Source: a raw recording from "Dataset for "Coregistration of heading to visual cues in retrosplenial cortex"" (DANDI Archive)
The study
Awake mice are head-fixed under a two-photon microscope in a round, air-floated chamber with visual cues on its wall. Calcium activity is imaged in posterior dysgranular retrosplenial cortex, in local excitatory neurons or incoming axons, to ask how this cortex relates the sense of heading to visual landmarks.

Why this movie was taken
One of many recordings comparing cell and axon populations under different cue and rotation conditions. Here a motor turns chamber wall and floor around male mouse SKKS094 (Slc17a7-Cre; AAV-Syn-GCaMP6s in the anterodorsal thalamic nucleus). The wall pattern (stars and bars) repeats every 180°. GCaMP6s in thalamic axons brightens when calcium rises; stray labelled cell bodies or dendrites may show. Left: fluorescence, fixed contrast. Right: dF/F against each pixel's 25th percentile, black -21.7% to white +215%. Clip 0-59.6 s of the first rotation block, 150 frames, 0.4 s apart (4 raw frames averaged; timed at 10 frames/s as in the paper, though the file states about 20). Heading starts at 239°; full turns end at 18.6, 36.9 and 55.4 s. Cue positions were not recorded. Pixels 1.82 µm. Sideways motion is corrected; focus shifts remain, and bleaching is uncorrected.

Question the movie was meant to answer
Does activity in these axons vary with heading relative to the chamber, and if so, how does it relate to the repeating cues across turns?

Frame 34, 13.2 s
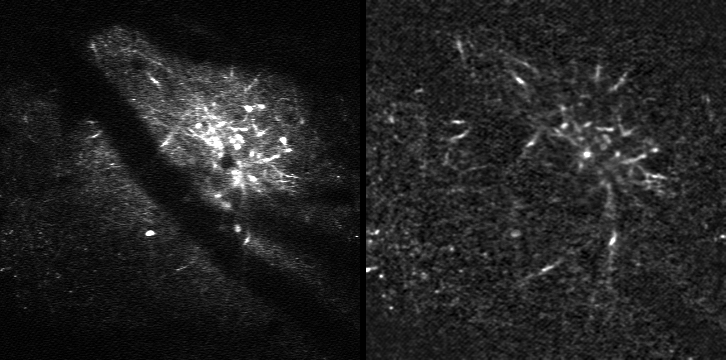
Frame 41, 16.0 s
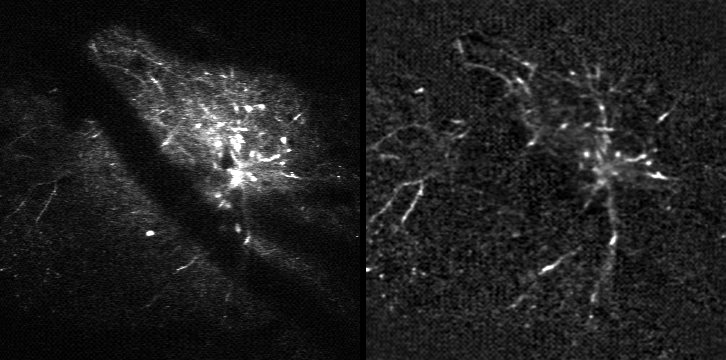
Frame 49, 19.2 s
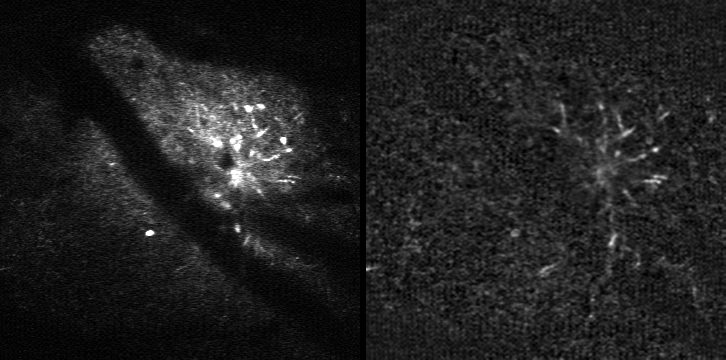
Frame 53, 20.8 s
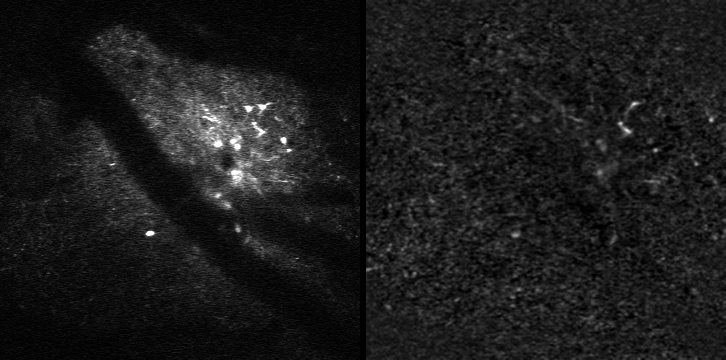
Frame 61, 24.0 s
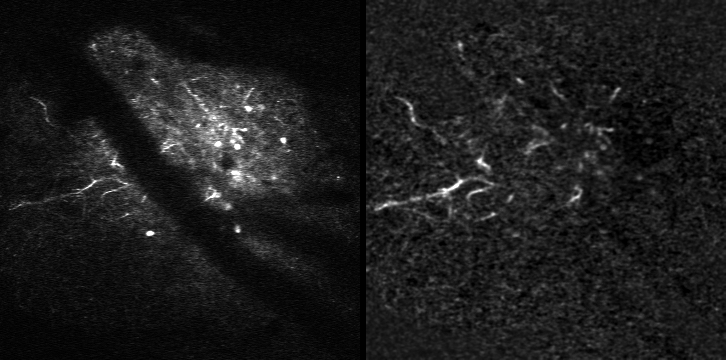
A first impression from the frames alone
The 42-44 s arbor looks like the processes active at 13-16 s, so it may be a recurring cell and not one revealed by the depth shift. The notes treat the 42.4-44.0 s arbor as newly revealed by the depth shift. In the close-ups, several of its parts sit where separate pieces lit at 13.2-13.6 s and partly at 16.0 s: an oblique segment toward the tip, a short segment at the wedge's inner edge, a node in the middle and a round spot above the dark gap. At 13-16 s the compact spot across the band was still bright, so the plane there had not yet left its early position. The simplest reading is one labelled neuron with two calcium rises. The epochs lie about 27.6-30 s apart, roughly 1.5 to 1.6 turns, so a 180° relation cannot be dismissed. Nothing comparably strong appears at the half-turn positions between them, though fragments near the same places show at 23.6-25.2 s. The position matches are by eye.

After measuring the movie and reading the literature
Half of a branching arbor lights up repeatedly
Eight of the 16 pieces of a branching structure thought to appear only after a focus shift had already lit up together in two earlier bouts, and do so again in a second recording, so they probably belong to one nerve cell; the other eight pieces do not all share this history.

The movie was taken to follow thalamic axons, but its most striking events are branching shapes resembling cut dendrites. Was the arbor of 42-44 s new, exposed by a change of focus, or seen before?

Half of it had been seen before. The map of 13.2-13.6 s fits the later arbor best at exactly zero shift. Of 16 segments, eight were lit at 13 s. Choosing them on that event alone, all eight rise again at 24 s and at 42 s, none at two control times, and all eight in a second recording of the same field. Between 19 and 39 s their traces correlate at 0.76. With the defining event left out the figure is 0.83, whereas the best eight of 16 in shuffled or displaced data never exceed 0.35. A factorisation without these masks found the same unit.

Several measurements limit the claim. All 16 segments together correlate only at 0.22. Four never join the earlier bouts and four behave in a mixed way. The 16 s rise is not a certain separate event: one segment of eight passes a strict test against the preceding decay. So there are three bouts, not two as first reported, and the '1.5-turn' spacing loses its special status.

Focus did change: the marker spot dims near 39 s. But it was bright at 13, 16 and 24 s. At 43 s the pieces lie further along their own axes, and seven of eight nearer the hub, as slices of a converging tree would in a displaced plane (inferred). Whether the four non-joining segments are another cell, or deeper parts of this one, is open; they rise earlier on average, but the second recording had its event at a bright-spot plane and cannot decide.

Averaging four raw frames and rigid registration could blur onset order and merge close events, and saturation flattens the last peak; none would create eight separated pieces that rise together at chosen times and again in another file. The 59.6 s excerpt does prevent any heading test with power. Preference for opposite headings came out non-significant (p=0.067; 0.12 with the second movie), with most passes silent.

The best explanation is one locally labelled neuron, probably an apical tuft, firing repeatedly. No soma, trunk or depth stack was available, so cell identity and dendrite are inferred. Correlated whole-tuft events are well known (PMC6974354; PMC11677229). The source paper keeps one of any ROIs correlated above 0.5, which would merge these pieces. Useful for reading this field, but ordinary biology.

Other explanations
1. Arbor newly revealed by the focus shift: rejected for the 8 group A pieces (two bouts with the marker spot at 247-253). Open for the 4 group B pieces, seen only when the spot is dim. Their mean half-rise is earlier (40.9 against 41.8 s), favouring another cell (about 65%), but at 0.4 s frames, with saturated A, one A piece rising at 40.3 s (contaminated by a neighbour, inferred) and B pieces not correlated with each other elsewhere. Group B's silence in rec_16005695 does not decide this, because the spot was bright (187-252) there at the event.
2. Chance overlap: rejected by independent selection and selection-matched nulls.
3. Focus or brightness change lighting fixed structures: unlikely (about 3%); spot steady, controls 0/8.
4. Two tightly synchronous neurons: about 15%; not excludable in one plane.
5. A branched thalamic axon: about 15-20%; no anatomy.
6. Heading or 180° tuning: not shown. Second harmonic R=0.76, p=0.067 in the main movie; R=0.58, p=0.12 with rec_16005695; first harmonic p=0.79 and 0.61. Near 130° only 1 of 3 passes in the main movie is active, near 180° 1 of 3, near 340° 2 of 3; in rec_16005695 0 of 3 near 340°.

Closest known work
Nearest: PMC6974354 (opened): GCaMP6 in V1 layer 5 tufts; branches of one neuron r=0.92, a different neuron 0.13 in its example, branch-specific events under 3%. Same: near-identical events across separated pieces. Differs: sparse reconstructed cells; here stray, unreconstructed label in RSC, r=0.70-0.83. Left as new: only that such a unit exists in this field.
PMC11677229 (opened): tufts over 100 µm in barrel cortex segmented by correlated pixels, several events per minute. Differs: area, task, intended labelling.
PMC10932540 (opened at keywords): ADN and RSC head direction by tetrodes; no dendrite imaging found. It cites Voigts and Harnett 2020 on RSC dendrites, not found by search and not read.
PMC10082791 (source, opened): ADN axons unimodal, visual axons bimodal; no such unit described in the passages read.

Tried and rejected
My first nulls compared post-hoc chosen segments with unselected shuffles; replaced by selection at 13 s only and selection-matched nulls. NMF without my masks gave one component with peaks near 13, 16, 24 and 43 s. Segments from six other events correlated only 0.05-0.10 outside their own windows; these were means over all segments, so compare with 0.22 for all 16 here, not 0.83. Strict step test for a separate 16 s event failed, 1/8. First depth-marker box missed the spot, corrected. Heading tests not significant.

